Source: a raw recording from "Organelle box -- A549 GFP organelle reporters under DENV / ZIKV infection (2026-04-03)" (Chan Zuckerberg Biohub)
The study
Live A549 human lung adenocarcinoma cells, each well carrying one GFP-tagged organelle marker, are filmed in 3D on a spinning-disk confocal in two uninfected replicate wells, one Dengue-infected well and one Zika-infected well. This marker has 34 fields: 17 uninfected, 8 Dengue, 9 Zika.

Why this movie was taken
It is one uninfected control field, from well B4, for comparison with the infected wells; it was not chosen for any event. Two grey panels show the same field. Left: GFP-tagged RPL36, a marker for ribosomes, as a maximum projection that may not span the whole cell depth (gamma 0.7, fixed contrast, brightest parts can saturate). Right: label-free phase, one plane. There are 4 frames, at 0, 6, 12 and 18 h after the first; filming began a few hours after virus was added to the infected wells. Scale 0.352 µm per pixel. Cells can move, divide or detach unseen between frames. Bleaching, drift and focus are not corrected. Fields of one well may overlap.

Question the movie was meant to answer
Without virus, how are the RPL36 signal and the cells' number, shape and arrangement at each time point, and does anything change over 18 h?

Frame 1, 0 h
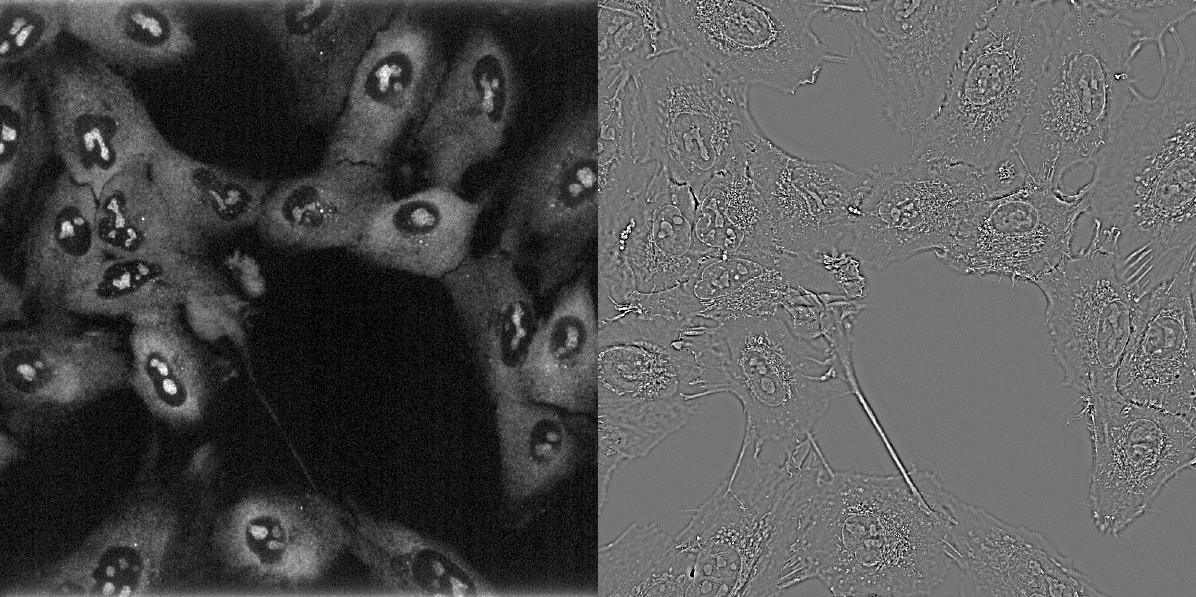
These A549 cells are engaged in making ribosomes and using them, and GFP-RPL36 marks both ends of that pathway. RPL36 is a protein of the large (60S) subunit: it is made in the cytoplasm, imported into the nucleus, built onto ribosomal RNA in the nucleolus, then exported within the new subunit. The frame matches this route, with the brightest signal in nucleoli, a dark nucleoplasm where little RPL36 lingers, and a diffuse cytoplasm, presumably mostly ribosomes too small to resolve. Many nuclei hold several or lobed nucleoli, as expected of growing cancer cells. Cytoplasmic brightness differs between neighbours, through expression or cell thickness. A few cells carry small perinuclear puncta, possibly lysosomes or reporter aggregates.

Dengue and Zika translate their RNA on host ribosomes, so this uninfected field sets the baseline for nucleolar form and RPL36 distribution.

Roughly two dozen cells, some cut by the field edge, form an incomplete epithelial sheet around open gaps. They are flat and well spread, with concave free edges that suggest tension between adhesions, and none is clearly rounded for mitosis. A thin RPL36-containing process spans the central gap, probably a stretched tail or retraction fibre. The ragged body near its upper end, with no visible nucleus, may be a cell fragment.

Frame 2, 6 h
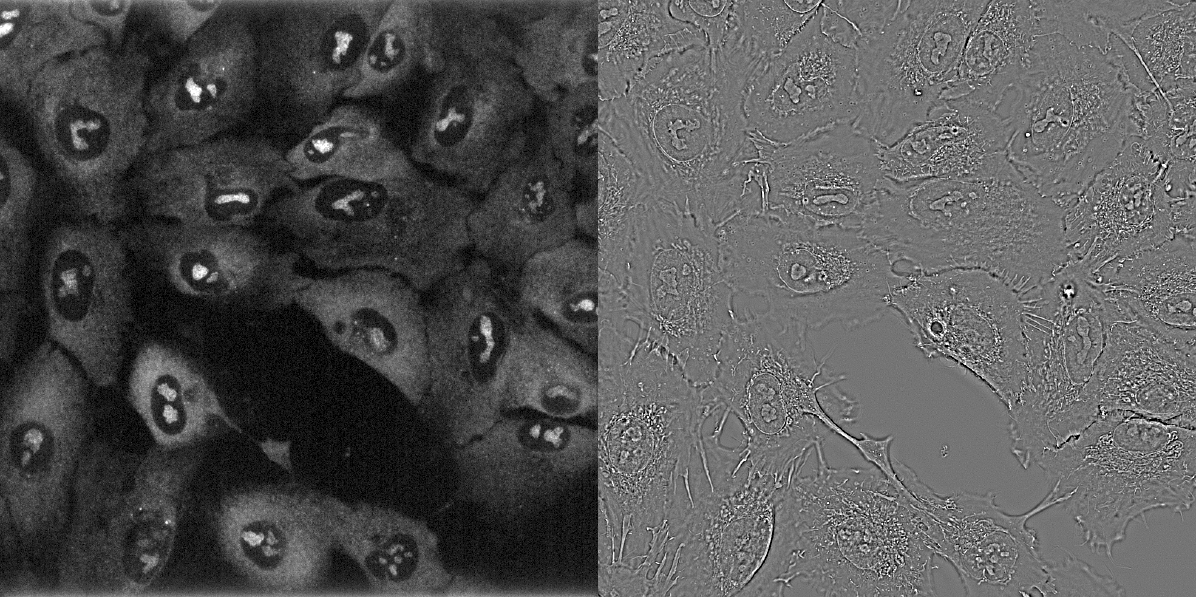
The uninfected cells are closing their sheet by spreading and migrating: bare substrate falls from about 23% to 8% of the field. The upper and lower-left gaps are now covered. The large central gap has narrowed to a slanting strip, cut off from a bare patch that remains at the lower-right edge. One cell below the strip has kept its place within about 4 µm, while its neighbour has probably moved some 20 µm inward, so cells contribute unequally. The lamellae doing this are thin: phase shows cell edges where RPL36 is barely detectable, so these margins probably hold little ribosome-rich cytoplasm. Thinning may also explain the dimmer cytoplasm of the widely spread cells. About five more nuclei are in view (roughly 27, from 22), but with six hours unseen, immigration and division cannot be separated; no cell is rounded and none has lost its nucleoli.

RPL36 remains concentrated in nucleoli, several now bar-shaped or compact, suggesting that subunit assembly continues.

The ragged body is gone from its earlier place. A process with a small RPL36-containing swelling now extends from a nucleated cell beside the gap, possibly the earlier strand remodelled, since its far end meets the same lower cell. One gap-edge cell has a round, RPL36-excluding compartment beside its nucleus, probably a vacuole.

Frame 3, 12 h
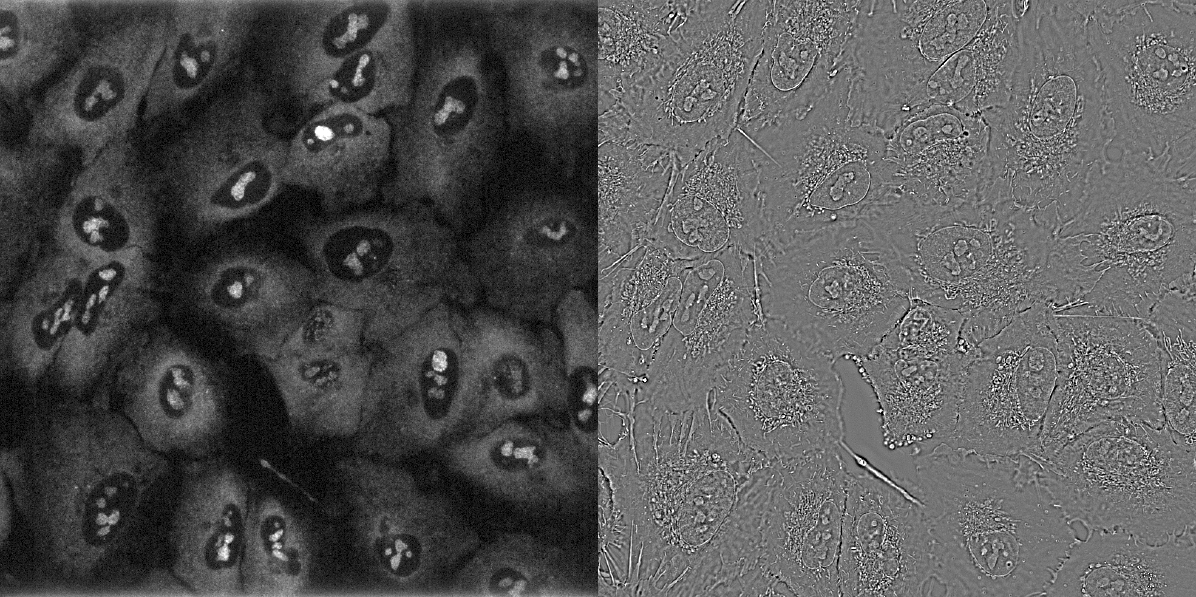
These uninfected cells are probably dividing as well as closing their sheet, yet the field holds no more nuclei than at 6 h (about 27 both times), so births seem offset by cells leaving the view. At the gap edge, two small neighbouring nuclei share a pattern seen in no others here: RPL36 is split among many small, dim bodies and the nucleoplasm is less dark. A rounder nucleus nearby is also dim but lacks the many bodies. The pattern fits daughters early in G1, since in other cells nucleoli disassemble in prophase and begin to re-form at telophase (PMC7957619). Their mother may be the gap-edge cell with the presumed vacuole, but mitosis itself went unseen. Two other close pairs, each near where one nucleus lay at 6 h, could be older sisters that have rebuilt bright nucleoli. One pair is parted by a straight cell border. In the other the nuclei touch, but each has organelle-rich cytoplasm on its outer side and a seam runs on from between them, favouring two cells over one binucleate cell.

Only a small opening, about 1% of the field, remains between the daughters and the cell opposite. That cell has lost its long process and spread into a rounded outline; the RPL36-containing strand now lying apart is probably its severed remnant. Elsewhere nucleoli stay bright and well defined, so ribosome production probably continues.

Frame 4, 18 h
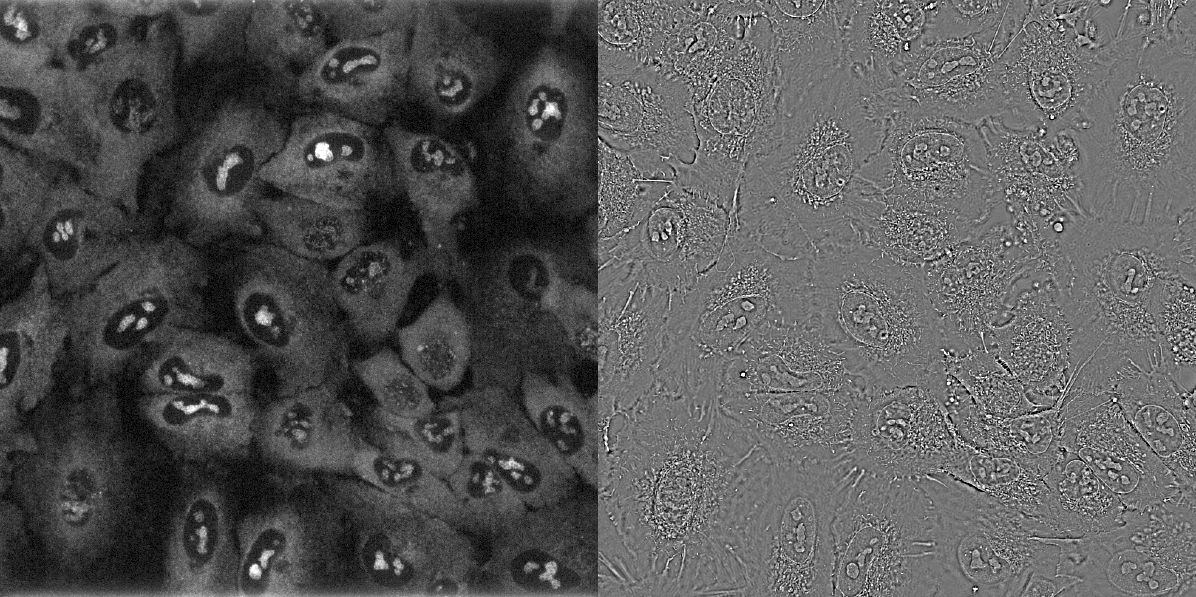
Crowding, probably driven largely by division, is now the main visible change: the field holds about 37 nuclei, several cut by its edge, up from about 27. Two small adjacent cells in the formerly open central region have no well-formed nucleoli; RPL36 is spread through their nuclei as fine specks, barely dimmer than in the cytoplasm. They are probably sisters just out of mitosis, before nucleolar assembly has concentrated RPL36 again. A nearby pair with small bodies, enlarging in one nucleus, looks slightly later. A third pair looks later still: two mirror-image cells share a straight border and hold bright, bar-shaped nucleoli. They lie where the cell opposite the daughters stood at 12 h, so that cell may have divided and already rebuilt its nucleoli. Several small nuclei below the youngest pair also have larger nucleoli, but the 12 h daughters cannot be followed confidently into any of them. Immigration may also add cells.

The central opening is closed, though small RPL36-poor spaces flank the youngest pair, perhaps thin lamellae or spaces left by mitotic rounding. The isolated strand is gone, its fate unseen.

Most other cells keep bright, distinct nucleoli and a dark nucleoplasm. Over 18 h, this control crowds and closes its sheet; dispersed nucleolar RPL36 appears in cells that look newly divided, so dispersal alone would not indicate infection.

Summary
A549 cells import RPL36 into the nucleus, build it into large ribosomal subunits in nucleoli and export these to the cytoplasm. That is known biology; the stills show where RPL36 accumulates, not its movement. At 0 h, roughly two dozen flat cells (22 nuclei) surround open gaps covering about 23% of the field, with bright, often lobed nucleoli, dark nucleoplasm and diffuse cytoplasmic RPL36. By 6 h they have spread and moved into the gaps as thin, ribosome-poor lamellae; the upper and lower-left gaps are covered and about 8% of the field is bare. By 12 h only a small opening remains, and a small pair of gap-edge cells holds RPL36 in many dim nuclear bodies, probably daughters rebuilding nucleoli. By 18 h the central opening is closed and about 37 nuclei crowd the field. The youngest-looking pair has only fine nuclear specks, and other close pairs have larger nucleoli. Migration and spreading thus dominate early closure, with probable division adding cells mainly after 12 h. Mitosis itself was never caught, and immigration may contribute.

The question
The movie answers this partly. Without virus, RPL36 stays concentrated in nucleoli and diffuse in cytoplasm in most cells at all four times. Typical cytoplasmic signal across the covered area shows no steady decline; only the brightest cytoplasm is dimmer after 0 h, by roughly a sixth, and thinning, bleaching and focus cannot be separated. Nuclear counts, including those cut by the edge, are about 22, 27, 27 and 37 at 0, 6, 12 and 18 h. Cells remain mostly flat, and the gapped sheet becomes nearly continuous, with smaller cells at 18 h. Arrangement is clear at all four times; the nucleolar change in probable daughters comes from 12 and 18 h. Two other uninfected fields, one from this well and one from the other, also contain adjacent cells with speckled RPL36 nuclei, so the pattern is not peculiar to this field. Division rate, tracking and how often the pattern occurs remain unresolved at six-hour intervals.

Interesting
1. Small paired cells at 12 and 18 h form an apparent series from fine nuclear specks through many small bodies to large nucleoli. This could order early G1 by nucleolar reassembly. One other uninfected field adds cells with diffuse RPL36 and no nucleoli, probably mitotic, which would come just before. Moderately sure; imaging every 10 minutes with a cell-cycle reporter would test it.

2. A large, apparently unpaired cell at lower left at 18 h also has a poorly defined nucleolus and little dark nucleoplasm, although what is probably the same cell had distinct nucleoli at 12 h. It could be approaching mitosis, under nucleolar stress, or merely out of focus, so dispersal may not be confined to new daughters. Low confidence; check the z-stack, then stain phospho-histone H3 and fibrillarin.

3. In one upper-central cell, probably the same at 6, 12 and 18 h, one nucleolus outshines others in its nucleus, by at least about twofold at 12 h. Part of it is saturated, which would understate the difference rather than create it. Nucleoli within a nucleus may differ in subunit assembly or RPL36 retention, though thickness or position in depth could mimic this. Fairly sure of the difference, unsure of the cause; test with unsaturated 3D intensities, nascent-rRNA labelling and RPL36 photobleaching recovery.

